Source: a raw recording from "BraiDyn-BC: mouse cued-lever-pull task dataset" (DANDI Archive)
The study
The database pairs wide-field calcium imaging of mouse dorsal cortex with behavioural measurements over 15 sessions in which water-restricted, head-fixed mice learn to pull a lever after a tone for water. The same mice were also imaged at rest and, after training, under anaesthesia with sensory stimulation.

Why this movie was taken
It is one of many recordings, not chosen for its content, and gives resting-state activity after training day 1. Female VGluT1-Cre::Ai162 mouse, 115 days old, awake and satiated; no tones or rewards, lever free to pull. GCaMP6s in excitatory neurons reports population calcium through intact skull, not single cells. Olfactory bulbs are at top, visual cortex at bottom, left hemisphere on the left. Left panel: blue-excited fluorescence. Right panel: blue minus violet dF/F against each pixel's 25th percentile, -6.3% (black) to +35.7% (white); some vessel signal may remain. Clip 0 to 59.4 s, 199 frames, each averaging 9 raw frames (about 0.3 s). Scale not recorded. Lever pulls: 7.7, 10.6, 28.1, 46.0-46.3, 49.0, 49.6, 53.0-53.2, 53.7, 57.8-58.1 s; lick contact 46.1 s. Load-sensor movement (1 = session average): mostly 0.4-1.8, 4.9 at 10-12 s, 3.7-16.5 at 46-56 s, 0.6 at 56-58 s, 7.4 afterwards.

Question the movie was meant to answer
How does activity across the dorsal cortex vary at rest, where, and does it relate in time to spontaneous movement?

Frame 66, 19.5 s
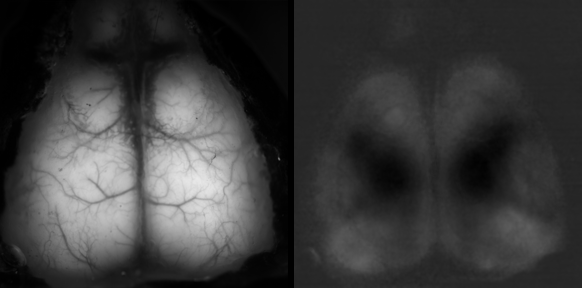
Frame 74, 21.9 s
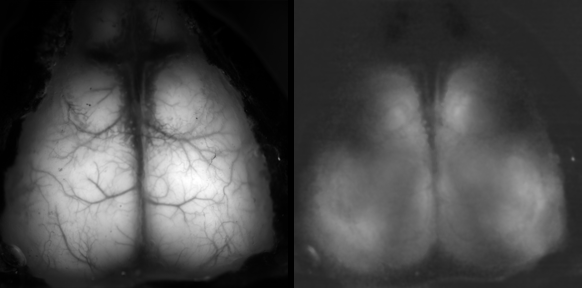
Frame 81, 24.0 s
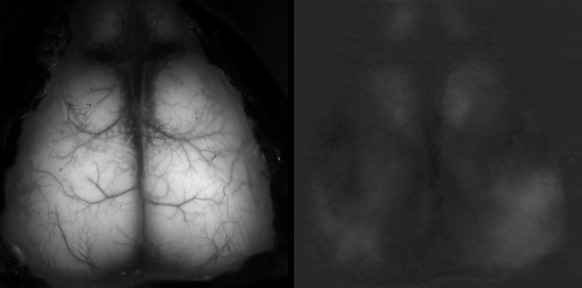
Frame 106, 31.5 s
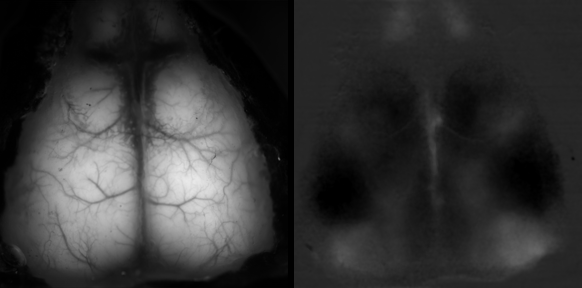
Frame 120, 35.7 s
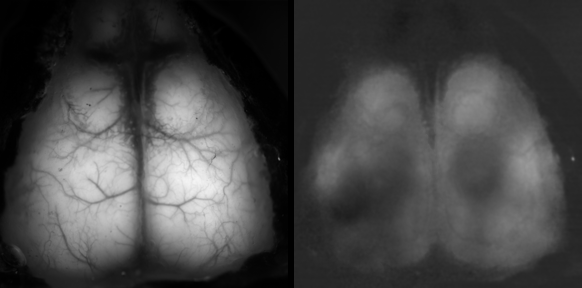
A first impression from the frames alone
The body map switches off as one sharply bounded bilateral unit during quiet. At 19.5 s two mirror-image dark territories, the right with a clear anterolateral extension, sit inside cortex that is raised around them. They closely resemble a negative of the limb/trunk-plus-forelimb shape lit at 49.5 s. Related pits return at 33.9, 35.4 and 35.7 s. The first had largely filled 0.3 s later (notes), which is fast for blood. This suggests that the body map can be withdrawn selectively from an otherwise active state, perhaps by postural stillness, reduced thalamic drive, or inhibition from face-related networks. Excitatory-cell imaging alone cannot tell inhibition from lost drive.

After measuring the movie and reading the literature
Dark limb-cortex pair marks a late rebound
In one resting mouse a matched pair of dark patches showed over presumed limb and trunk cortex for about a third of a second, because in that one event the region was late to rebound from a dip shared by most of the cortex; similar pairs appear in other mice but only about half arise this way.

Tests that could not be run come first: no paw or trunk mapping, video, muscle recording, raw 30 Hz or separate violet data were available. Area names are positional and no cause was tested.

At 19.5 s (one frame) a mirror-image dark pair does lie over presumed limb/trunk cortex with an arm toward forelimb cortex. Outside visual cortex it resembles the negative of the 49.5 s shape (r=-0.76, Dice 0.75), but visual cortex is bright in both. The pair is visible in blue alone. Subtracting a broad violet rise of 3-4% deepens it: in blue the trunk is 2-3% below its clip baseline and the arms are above it. That baseline is the pixel's 25th percentile in this clip, not a true rest level.

'Switched off from an otherwise active state' fails on timing in this event. Activity fell across most of the cortex, frontal and face cortex bottoming at frame 64, then rebounding by 6-8% between 65 and 66 while the trunk stayed flat. The limb/trunk territory recovered 0.3-0.4 s later, about one averaged frame. The later events differ: trunk core only at 33.9 s, and at 35.4-35.7 s a trunk above baseline inside a brighter surround.

Paired pits occur in 5 of 5 other movies, 14 events in four awake clips and one under anaesthesia, where the pair sits beside visual cortex lit during a flash. Stillness of an awake animal is thus not required. Other regions have pits as well. Counts do not exceed smooth noise of the same covariance; one trunk contrast, in other2, narrowly did.

The late-rebound account cannot be stretched to all pits. Of 15 in awake clips, 8 are dominated by the surround rising, 6 by the trunk falling and 1 is a tie; a shared dip came first in 7. Nor is there a fixed recovery order: limb/trunk is last in 25 of 68 dips, above chance but equal to visual cortex, and its delay is significant in 1 of 5 clips (3 of 5 in blue). Slow indicator decay may contribute.

The source passages read do not report this. The nearest paper opened, PMC13345138, already describes symmetric state/anti-state patterns in spontaneous wide-field activity. What is left is one well-timed example in one mouse: an ordinary bilateral mode in its low phase, rejoining late. Selective local withdrawal remains possible for some other pits.

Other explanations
1. Selective withdrawal of the body map (first reader). For: in 6 of 15 awake pits the local trunk fall exceeds the surround's rise, and other5 frames 46-48 drop 5.7% with the arm low, although the surround was falling too (-3.1%). Against, at frame 66: shared fall, trunk flat from 65 to 66. About 10% for frame 66; not excluded for some other pits.
2. Blood-correction artefact. For: violet rises 3-4% around frame 66 and arm blue is above zero; trunk blue is within about 0.5% of zero in several other pits. Against: the violet rise lacks the pit's shape; blue alone shows the pair; in other5 frames 71, 125, 190 blue is clearly low with little violet change. It deepens the pit and cannot make it alone. About 5%.
3. Stillness, freeze or muscle-tone change. For: load is low at the main pits (0.5, 0.4). Against: low load is the norm there, pits occur at 1.1-2.1 in other3 and other5, and a bilateral pair also appears in the anaesthetised clip at frames 47-49, beside bright visual cortex during the 13.5-14.5 s flash. Movement video was not available, so not excluded. About 5%.
4. Contrast with a raised surround. Explains 35.4-35.7 s, where trunk is above baseline; not all of 19.5 s.
5. Slow indicator decay. If it were the cause the trunk should lag in falling too. In corrected data it does slightly (mean 0.063 s, p=0.016), in blue not (0.024 s, p=0.25). Not excluded as a contributor.
Inhibition versus lost drive cannot be told apart.

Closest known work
Nearest opened: PMC13345138 (preprint, wide-field voltage, awake mice). Spontaneous activity resolves into recurring patterns of activated or deactivated regions, mostly symmetric across the midline at low frequency, with several state/anti-state pairs. Same: bilateral modes that also appear with opposite sign at rest. Differs: voltage indicator, global signal removed, no limb/trunk pit or recovery order in the passages read. Left as new: only the description of one limb/trunk pit as a late rebound, n=1 event closely timed.
PMC5328594 (opened): spontaneous GCaMP motifs, bilateral maps, thalamic spikes linked to cycles of wide-scale inhibition/excitation with long depressions. Differs: spike-triggered averages.
PMC5883328 (opened): limb sensorimotor cortex correlates positively and barrel cortex negatively with running (VSFP). Differs: running, no rest pits.
PMC9867602 (opened): cortical motifs and lags against striatum; no matching passage on limb pits.
PMC6608481 (Vanni and Murphy 2014): tried, not in the open collection; by title a possible closer precedent, untested.

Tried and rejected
Duplicated frames: none. Saturation: none in the left-panel ROIs except right trunk (10% of samples). Violet as sole cause: rejected. Whole-map negative of 49.5 s: rejected, visual cortex has the same sign. More pits than smooth noise: not found; whole-clip surrogates spread movement variance into quiet time, so quiet or partial runs were added, same answer for counts. Contrast exceeded the surrogate limit in other2 only, among trunk tests. Tie to lowest load: not found. Whole-frame cross-correlation lag: 0-1 frame for trunk in nearly all pairs, except frontal in other3 (5 frames), not informative. My own wider claim of a recovery order was weakened by the stricter run: pooled mean lag 0.12 s or 0.15 s, but not consistent by clip, and dips were pooled as independent.
Processing: averaging 9 raw frames (0.3 s) limits timing of a 0.3-0.4 s lag to about one frame; the sub-frame values are interpolated. Baseline is each pixel's 25th percentile in this 59-s clip, so 'below zero' depends on the excerpt, not on a true rest level. Violet subtraction deepens the pit. None of these makes the shape or the trunk's later rise in blue. Violet was only inferred as blue minus corrected from 8-bit panels. Not run: paw/trunk mapping overlap, video/EMG, 30 Hz data, interneuron imaging.

